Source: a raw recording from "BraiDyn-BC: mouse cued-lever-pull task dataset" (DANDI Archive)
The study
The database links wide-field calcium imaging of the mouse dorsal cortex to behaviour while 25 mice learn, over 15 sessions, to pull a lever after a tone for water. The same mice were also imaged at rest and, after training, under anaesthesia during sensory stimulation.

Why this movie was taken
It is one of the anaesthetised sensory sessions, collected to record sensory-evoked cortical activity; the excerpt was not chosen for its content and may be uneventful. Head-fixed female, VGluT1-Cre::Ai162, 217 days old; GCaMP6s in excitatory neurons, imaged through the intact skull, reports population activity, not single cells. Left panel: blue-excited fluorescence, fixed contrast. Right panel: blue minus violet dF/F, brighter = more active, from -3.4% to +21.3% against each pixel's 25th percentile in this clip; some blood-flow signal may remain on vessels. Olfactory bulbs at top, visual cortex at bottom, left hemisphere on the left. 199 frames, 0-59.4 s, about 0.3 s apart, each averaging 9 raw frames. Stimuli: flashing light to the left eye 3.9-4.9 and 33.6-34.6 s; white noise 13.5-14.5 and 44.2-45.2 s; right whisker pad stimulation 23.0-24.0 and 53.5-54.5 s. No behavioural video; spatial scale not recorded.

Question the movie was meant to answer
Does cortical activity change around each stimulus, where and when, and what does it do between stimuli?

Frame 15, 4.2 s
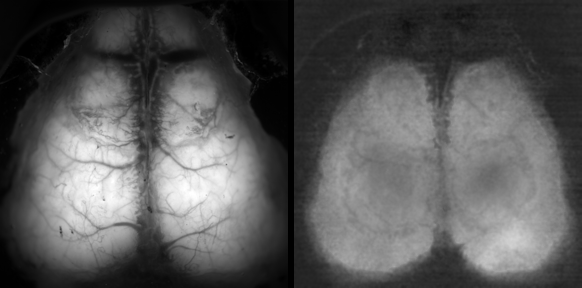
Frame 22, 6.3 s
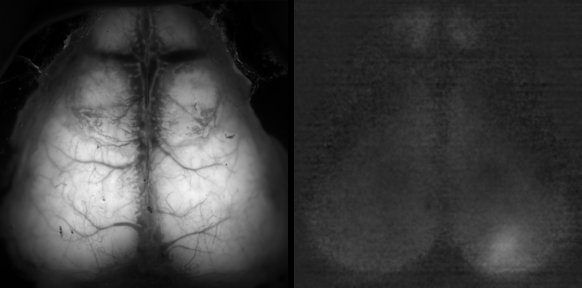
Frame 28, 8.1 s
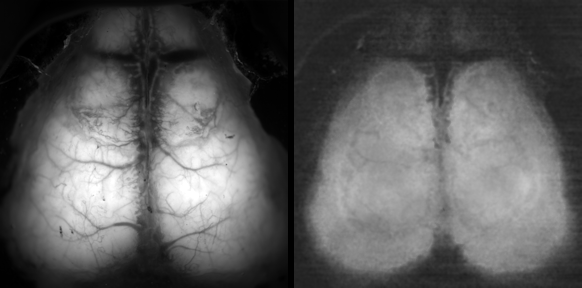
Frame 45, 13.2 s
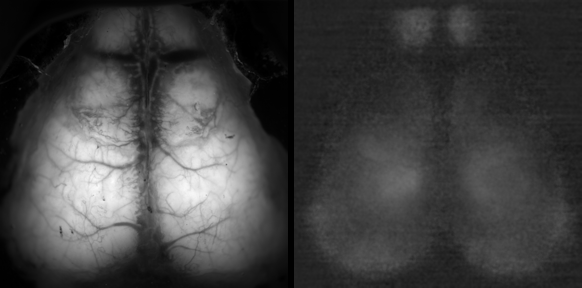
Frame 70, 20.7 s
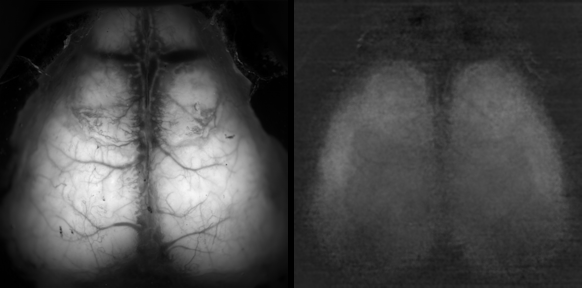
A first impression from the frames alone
Flash-period foci and spontaneous posterior starts seem to occupy different parts of posterior cortex. Seen: at 4.8, 6.3, 33.3, 33.9 and 35.4 s the bright focus is compact and sits well lateral of the midline, probably in primary visual cortex. At 9.9 s, and less clearly at 55.8 s, posterior activity is brightest right beside the posterior midline notch on both sides (probably medial visual or retrosplenial cortex). Inference: position could separate sensory drive from spontaneous ignition even when the times overlap. On this reading, the left focus at 33.9 s mirrors the right one and looks more visually driven than spontaneous, for example by stray light to the other eye or by callosal input. The broad starts at 3.3 and 50.7 s are less clear.

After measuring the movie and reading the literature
Flash spot stands out; wave starts overlap
In two of three anaesthetised mice a light flash to one eye was followed by an unusually strong, compact, lingering spot in the opposite visual cortex, but where the big spontaneous waves began at the back of the brain varied from near the midline to broad, so one wave's starting place did not reliably reveal its cause.

What could not be tested comes first: full-rate onsets, atlas registration, covering an eye, and more than five flashes. Area names are inferred.

Cortex-wide activity waxes and wanes every few seconds in this anaesthetised mouse, with or without stimuli. The reader proposed that flash activity is lateral while spontaneous waves start beside the midline.

The flash foci are there. Searching all right posterior cortex, the most compact bright spot follows both flashes at half the hemisphere's width, about twice as strong as any spot at other times. Across three mice this holds for 4 of 5 flashes; in the third mouse, flash-free frames match it. The medial event at 9.3-9.9 s is also real, leading the flash site by 0.2-0.5 s.

A strict rule for starts fails. In this clip one of five posterior starts remote from flashes is clearly medial; four are broad, within one quarter of a frame interval. Pooled over three mice, five of ten are medial-first, five are broad and none is clearly lateral-first. So a medial bias of spontaneous starts survives, and in rec_16130754 the first-rise positions of two flash and three flash-free starts do separate. I cannot exclude that bias. But a single broad wave could not be assigned, and the flash starts themselves are lateral by less than 0.1 s. Many other waves begin centrally or frontally. The reader compared lingering foci with wave starts.

Against a simple flash response, the right excess begins before the stated flash in both trials. Labels may be late, but the alignment is not significant, and shift tests with two flashes cannot decide.

The left focus at 33.9 s is compact and appears promptly in one of two trials; both flashes in rec_16130754 give bilateral foci. Left leads right at 33.6 s, as in several other waves, so callosal triggering from the right is not favoured; a visual origin is about even.

Processing limits: nine-frame averaging blurs onsets to 0.3 s; subtracting each pixel's 25th percentile and clipping near black distort troughs; blue-minus-violet subtraction may leave blood-flow signal; one minute was excerpted. These could blur or shift start sites by fractions of a frame and could hide a real lead, but would hardly make a one-sided compact spot. No light leak was found.

The source paper reports averaged right VISp responses. Nearest is PMC9722264: initiation of slow waves depends on modality. What remains is a small descriptive case: a known visual response on variable slow waves, with late lingering worth a full-session check.

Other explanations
1. Probabilistic bias: flash-free posterior starts tend to be medial and flash starts lateral, though not separable wave by wave. For: 5 of 10 medial-first, 0 of 10 clearly lateral-first, rec_16130754 positions. Against: 5 of 10 broad; flash starts lead laterally on the right by only 0.02-0.08 s (rec_16130754) or not at all (main 33.6 s). Not excluded, about 35%, and compatible with the main explanation. As a strict rule: under 10%.
2. Event labels about 0.6 s late in this clip, making the 3.3 s start flash-evoked. For: several waves slightly precede their labelled stimuli, while rec_16130754 waves follow by 0.3-0.6 s. Against: alignment not significant (p=0.13 circular, 0.39 independent). About 35%. It would not change 30.3, 46.5 or 55.2 s.
3. Chance slow-wave activity rather than a flash response: circular shifts cannot exclude it (p=0.16 and 0.13, close to the floor set by two long windows in a one-minute clip). Excess before the stated flash fits it; the paper's averaged VISp map argues against. About 15%.
4. Left focus visually driven (stray light, ipsilateral or callosal). For: both rec_16130754 flashes, trial 2 here. Against: absent in the first 2.4 s of trial 1 and in rec_16130892; left leads right by 0.19 s at 33.6 s, as in the 6.9, 36.0 and 50.1 s waves, which disfavours right-to-left callosal triggering. About 50%; route untested.
5. Light leak, display or blood-flow residue: about 5%; violet channel alone not available.

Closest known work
Nearest: PMC9722264 (opened): in the slow-wave state, initiation site and direction of evoked waves depend on modality, visual waves start posteriorly, responses depend on time since the last spontaneous wave, and spontaneous waves mostly run front to back. Same: sensory-specific initiation against variable spontaneous waves. Differs: isoflurane, 10 ms flashes, no medial-versus-lateral comparison in the passages read.
PMC5401891 (opened): spontaneous waves fall into motifs with somatosensory or visual origin; not related to sensory responses.
PMC6510533 (opened): awake mice; bilateral ongoing activity strongest near the midline, weaker in monocular V1, adding to unilateral visual responses.
PMC10011502 (opened): front-to-back and back-to-front waves under ketamine/xylazine.
PMC4458613 (opened): gratings activate retrosplenial cortex, so medial activity can be visual.
PMC7171107 (abstract only): callosal activation alone did not suffice to drive evoked visual cortex responses.
Left as new: only the descriptive medial-versus-broad starts and the late compact focus in these clips.

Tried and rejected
Strict lateral/medial split of starts: came out against the claim at 20, 35 and 50% rise. Flash light leak: rejected. Timing offset: not significant. Right-to-left callosal triggering at 33.6 s: not favoured. Site-free focus search: supports 4 of 5 flashes. Circular-shift test of foci: uninformative, 2 flashes or fewer per clip. My earlier statement that foci peak 1.5-2.4 s after every flash was wrong: right peaks are 1.5-2.7 s. My earlier headline that spontaneous waves start as often at the flash site is dropped: none of 10 is clearly lateral-first.
Could not be run: full session, 30 Hz onsets, atlas registration, eye covering.

